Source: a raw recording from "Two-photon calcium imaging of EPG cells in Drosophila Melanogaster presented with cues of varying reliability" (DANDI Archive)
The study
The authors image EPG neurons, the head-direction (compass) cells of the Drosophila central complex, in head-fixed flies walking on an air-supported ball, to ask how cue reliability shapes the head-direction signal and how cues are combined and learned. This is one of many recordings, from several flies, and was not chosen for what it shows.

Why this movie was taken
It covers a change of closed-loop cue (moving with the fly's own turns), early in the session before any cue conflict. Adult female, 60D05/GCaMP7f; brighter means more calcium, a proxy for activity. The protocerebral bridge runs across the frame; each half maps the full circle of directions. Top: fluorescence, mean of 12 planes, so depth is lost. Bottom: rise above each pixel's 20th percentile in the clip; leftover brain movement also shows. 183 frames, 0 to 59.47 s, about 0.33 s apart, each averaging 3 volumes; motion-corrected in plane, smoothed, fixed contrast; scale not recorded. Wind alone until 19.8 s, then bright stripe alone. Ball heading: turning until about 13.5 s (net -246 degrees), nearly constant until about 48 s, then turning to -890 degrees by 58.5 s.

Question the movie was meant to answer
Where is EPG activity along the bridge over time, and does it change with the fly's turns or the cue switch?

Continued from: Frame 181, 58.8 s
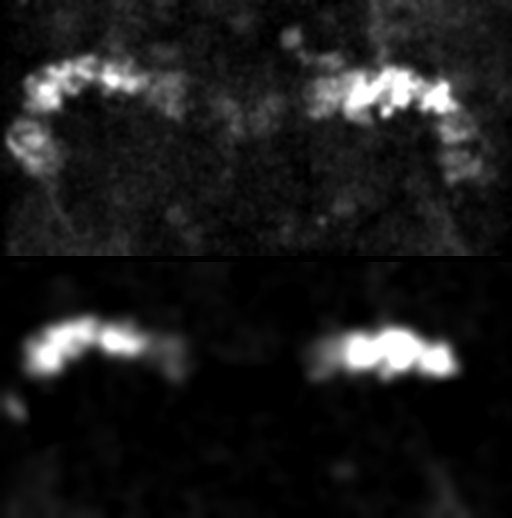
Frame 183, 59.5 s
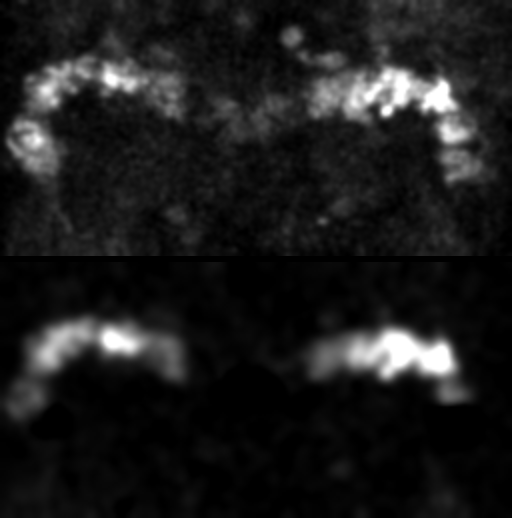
The EPG bump continues in the same direction but more slowly, and weakens as the clip ends. In the right half, the old peak fades steadily, leaving the third and fourth glomeruli from the outer end strongest. The second is only just above its quiet level at 59.1 s, then clearly rises at 59.5 s, as excitation reaches a site that was suppressed ahead of the bump. In the left half, the second and third patches dim, the fourth becomes the clear peak and the fifth strengthens.

The listed turn ended by 58.5 s, so this is probably either calcium lag or further turning. Faint signal also returns in the left outermost patch, on the trailing side, and raw fluorescence recovers slightly near the midline. Weaker bump-driven inhibition could explain both.

Across the clip, the bump follows turns in direction during 6 to 9.8 s and most of 49.5 to 58.8 s, but it lags fast turns, ends the first turn near its start, and once moves against the ball. While the fly does not turn, the bump dims but stays put. The wind-to-stripe switch produced no visible jump, and a quiet fly made that a weak test of the stripe.

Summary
EPG neurons carry the fly's heading as one activity bump in the ellipsoid body, which their axons copy into each half of the protocerebral bridge (PMC9477501). Under wind, a broad bump straddled the map's wrap-around point, occupying the outer ends and midline. It widened by 4.6 s with little net turning, moved about 40 degrees onward during a 100 degree turn from 6 to 9.8 s, lost its shape at 10.5 to 12 s, and re-formed near its start. While ball heading was constant, the bump dimmed through the switch at 19.8 s but did not move, and it persisted weakly until the fly turned again at about 49.5 s. The display hides it because the quiet stretch largely sets the baseline. Both copies then strengthened and rotated together until 55.2 s, lagging the fast turn and pausing with the ball. Activity then faded and re-formed about two and a half glomeruli back (55.9 to 57.5 s), and rotated onward again to 59.5 s. Turning signals probably energise and rotate the bump, while recurrent excitation and inhibition probably keep it single.

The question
This movie answers the question partly. Location is clear throughout except at 10.5 to 12 s and around 56 s, when the bump is nearly flat: outer ends and midline from 0 to 49.3 s, then matched groups moving across each half. Movement with turning is best shown by 49.3 to 55.2 s and 57.8 to 58.8 s. Over 49.3 to 54.2 s the bump advanced about 185 degrees while the ball turned roughly 260. The early turn of 246 degrees left the bump near its start, either because it failed to follow or because an onward lap was hidden while it was flat. Frames from 18.3 to 22.2 s show no jump at the cue switch, at most a drift of half a glomerulus. The decline in strength began before the switch, and the fly was not turning, so an effect of the stripe on bump strength or anchoring remains unresolved.

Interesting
First, the bump seems to survive about 28 s of near-constant heading at low strength. When it left at 50 to 52 s, the right outermost glomerulus and the innermost left one lost nearly half of their quiet raw fluorescence, while structures around the bridge stayed in focus. Confidence is fairly high that activity persisted, low for whether the stripe or recurrent memory held it. Another fly in this dataset kept its bump in place for 13 s without turning, and heading signals are known to persist in flies standing still in darkness (PMC9477501). Repeating this in darkness, with walking speed recorded, would separate the causes.

Second, glomeruli ahead of the strong bump also fell below their quiet level, which may show inhibition. Ring neurons and Delta7 neurons are both candidates (PMC10353971). Confidence is moderate. Silencing each should reduce the dip.

Third, activity moved against the ball at 55.9 to 57.5 s. The old site faded as the new one grew, and the left glomeruli on the onward route stayed low, so a hop is more likely than a hidden lap. By 58.5 s the bump matched its earlier relation to heading within about 30 degrees, which would fit stripe anchoring. Confidence is low. Finer ball velocity and faster imaging would decide.

